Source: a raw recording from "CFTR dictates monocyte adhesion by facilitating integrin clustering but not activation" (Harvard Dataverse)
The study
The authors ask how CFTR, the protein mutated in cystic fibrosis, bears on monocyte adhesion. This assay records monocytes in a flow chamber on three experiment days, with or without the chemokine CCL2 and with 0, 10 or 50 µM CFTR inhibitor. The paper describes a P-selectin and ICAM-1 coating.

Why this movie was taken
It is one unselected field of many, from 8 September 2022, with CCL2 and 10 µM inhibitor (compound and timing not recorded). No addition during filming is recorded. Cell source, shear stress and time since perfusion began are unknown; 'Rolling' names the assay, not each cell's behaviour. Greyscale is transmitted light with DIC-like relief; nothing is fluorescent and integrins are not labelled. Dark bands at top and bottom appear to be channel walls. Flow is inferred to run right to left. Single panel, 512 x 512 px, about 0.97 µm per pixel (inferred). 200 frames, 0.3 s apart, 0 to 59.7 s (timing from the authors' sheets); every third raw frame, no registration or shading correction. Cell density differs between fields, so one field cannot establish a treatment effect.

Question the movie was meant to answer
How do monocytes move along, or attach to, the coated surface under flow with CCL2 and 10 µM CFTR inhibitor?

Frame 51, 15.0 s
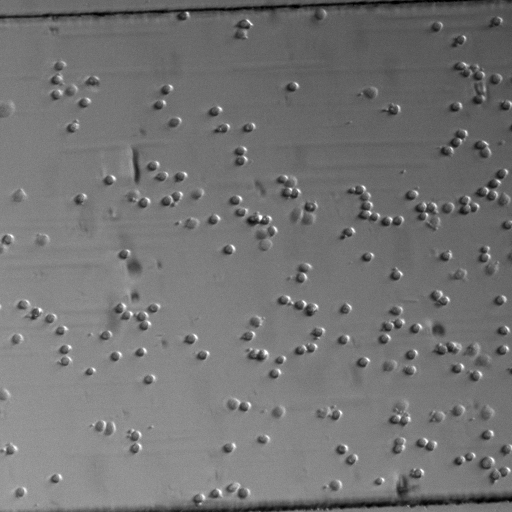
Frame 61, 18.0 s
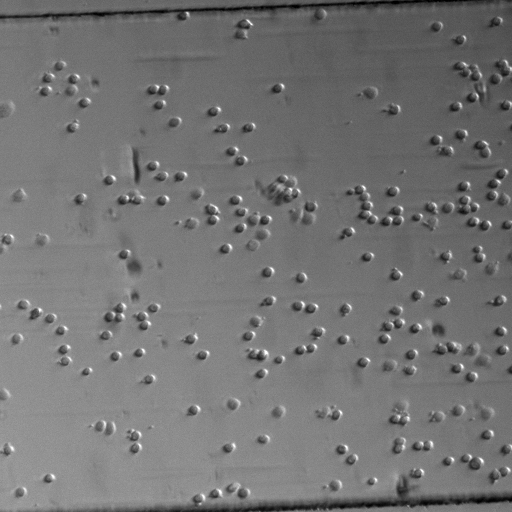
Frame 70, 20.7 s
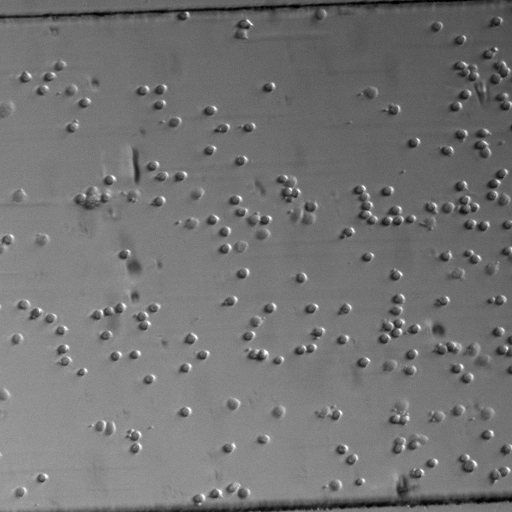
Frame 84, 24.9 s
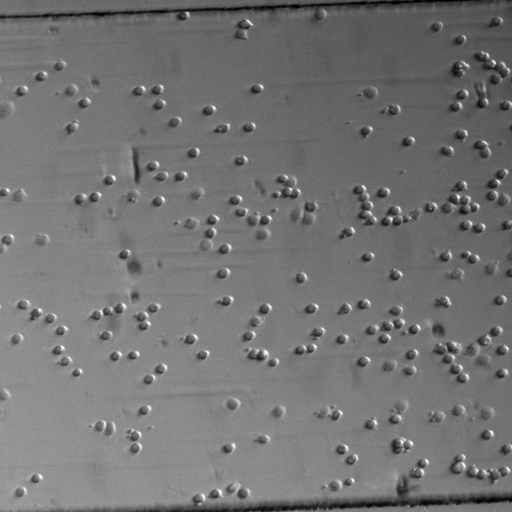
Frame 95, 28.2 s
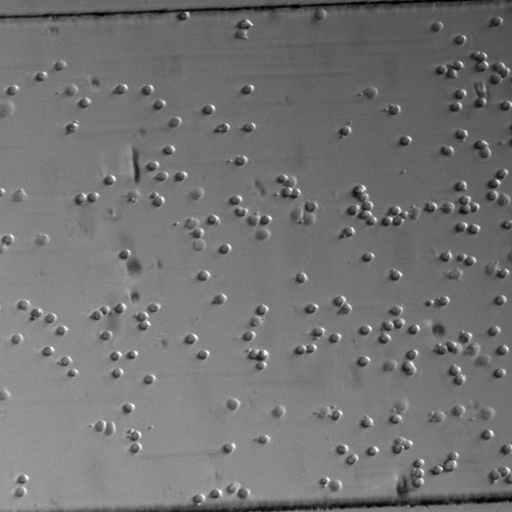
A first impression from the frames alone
A large and a small cell creep as one doublet for over 30 s. When they part, the large one skips and the small one nearly stops. Seen: a clearly larger cell moves with a small partner from about 15.0 s. The partner swings from the downstream side over the top to the upstream side by about 30 s, then trails for nearly 20 s. Measured by eye on the close-ups, the doublet creeps at roughly 2 µm/s. The large cell meets a held pair at about 46.8 s and the link fails between 49.8 and 51.0 s. The large cell then covers about 25 µm in 1.2 s and lodges in the next group. The small one, creeping at about 1.7 µm/s before the encounter, falls to well under 1 µm/s and is almost still from 54 s. Inference: the small cell, with lower drag or more surface bonds, acted as a trailing anchor while the large one pulled it. Each then showed its own behaviour once uncoupled. The notes do not describe this pair, and most other contacts failed within seconds. Alternatively, the held pair simply blocked the small cell or it arrested independently at that time.

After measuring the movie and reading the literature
Large and small monocyte creep together, then part
In one pair, a large and a small white blood cell crept along a coated channel in contact for about 30 seconds, until the large one ran into other cells and later jumped ahead, and the small one almost stopped.

Rolling monocytes bind the coated wall through short-lived bonds (established knowledge), so their speed is irregular. Does this unequal pair show one cell braking another? The decisive tests, full-rate frames and labelling or blocking the link, cannot be run here. Everything below rests on one pair and one parting.

The encounter is real. The larger cell, moving at about 3 µm/s, caught the smaller one, creeping at about 0.9 µm/s. They touched at about 16.5-17 s, not 15.0 s. The small cell swung over the top and ended upstream by about 30 s. From then until 46.5 s their spacing stayed within 10.7-11.4 px over about 30 px of travel, and their steps correlated at 0.64 against at most 0.36 when shifted in time. This shows coupled movement; what links them is not visible.

The parting differs from the first account. At 46.8 s the large cell ran into two held cells and a gap opened at once, from 11.1 to 14.1 px. The small cell still crept on at 1.25 µm/s for 3 s, with no step correlation, though on only 10 steps. At 49.8-50.4 s the large cell broke free, covering about 23 µm in 0.6 s. The small cell lurched about 3 px and slowed to 0.2 µm/s. Loss of visible contact therefore did not stop it. The lurch and stall do coincide with the release, which favours a causal link.

How surprising is that coincidence? Moving tracks in this movie drop below 0.35 µm/s in 31 of 122 windows, 8 of 21 for isolated cells. A stall in a given 0.9 s has a chance of about 0.09: unremarkable, but not negligible evidence. The vehicle field gives 6 of 484 windows; with one field each, this is no treatment effect.

Moving pairs are not special to this field. One clear pair was in contact for about 20 s in a vehicle field and another for about 24 s in another treated field. Two further treated fields, with few moving cells, gave none. Neither comparison pair repeated the stall: the vehicle partners both rolled on at about 2 µm/s, and in the treated pair one skipped while the other kept rolling. In 20 automatic partings no trailing cell stalled, a weak negative because the search misses large skips and the reported pair.

Rolling doublets that fall apart are known for mouse neutrophils linked by L-selectin and PSGL-1 (PMC5437312); jumps on tether release are known for single cells (PMC4928115). The source paper could not be opened; the record mentions no pairs.

Verdict: a genuine example of a known kind of encounter. Coupled movement is shown in one pair. The trailing-anchor cause is untested and weakened by the early gap.

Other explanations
1) Trailing anchor: the small cell braked the large one and was pulled until the link broke. Likelihood about 0.2.
- For: fixed spacing, correlated steps, intermediate speed, and lurch plus stall at release.
- Against: visible contact was lost at 46.8 s, the small cell kept its pace for 3 s across a gap, and step correlation vanished (-0.13, n = 10). It survives only with an unseen tether across about 2-3 µm.
2) Hydrodynamic effect of the hop. About 0.1. For: timing. Against: nothing measured; flow was not tested.
3) The held pair blocked the small cell. Under 0.05. Against: it stalled at x about 417 px, clear of the held pair (about 395-405 px), and still crept at 0.2 µm/s.
4) Identity swap or tracking artefact. Under 0.03. Against: size difference and close-ups.

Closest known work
Nearest: PMC5437312 (passages read). L-selectin N138G mouse neutrophils roll as doublets, triplets and larger clusters in venules, and form more secondary interactions on P-/E-selectin in vitro. Clusters are unstable and dissociate; L-selectin-PSGL-1 links them. Same: rolling doublets that later separate. Different: mouse neutrophils, mostly a mutant phenotype, no unequal pair and no speeds before and after parting in the passages read. Left as new: only a measured description of one unequal monocyte pair.
PMC4928115 (passages read): breaking a load-bearing tether causes a forward microjump of a neutrophil rolling on P-selectin. Same: a skip on release. Different: cell-to-surface tethers, single cells.
PMC3656870 (passages read): CCL2 (MCP-1) promotes monocyte arrest through membrane tethers on VCAM-1. Same: chemokine-driven monocyte slowing. Different: AFM, THP-1 cells, no doublets.
PMC13685610 (passages read): same group, actin cortex and integrin clustering; no rolling pairs.
PMC8230032 (abstract only): review of neutrophil tethers.

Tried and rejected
- The first tracker locked onto the wrong cell before frame 70 and lost the large cell at its jump; replaced by a sub-pixel tracker re-seeded in three segments.
- The automatic doublet search did not recover the reported pair, so its counts are not a census.
- The separation test found 20 partings and no trailing cell below 0.35 µm/s; only 1 was in this movie.
- In field 2 the tracker gave 0.03 µm/s for one partner after parting, which looked like a repeat. Close-ups show that partner skipped away at frames 83-85 and the tracker stuck to a blurred fixed cell. Rejected: one partner skips there, but the other rolls on at about 3.5 µm/s.
- The vehicle pair was first called a 30 s doublet. Close-ups show a gap by about frame 70, so visible contact is about 20 s.
- Some listed doublets in dense fields change partners or sit in clusters and are not used.
- Automatic tracks include lodging cells, so stall rates are descriptive.

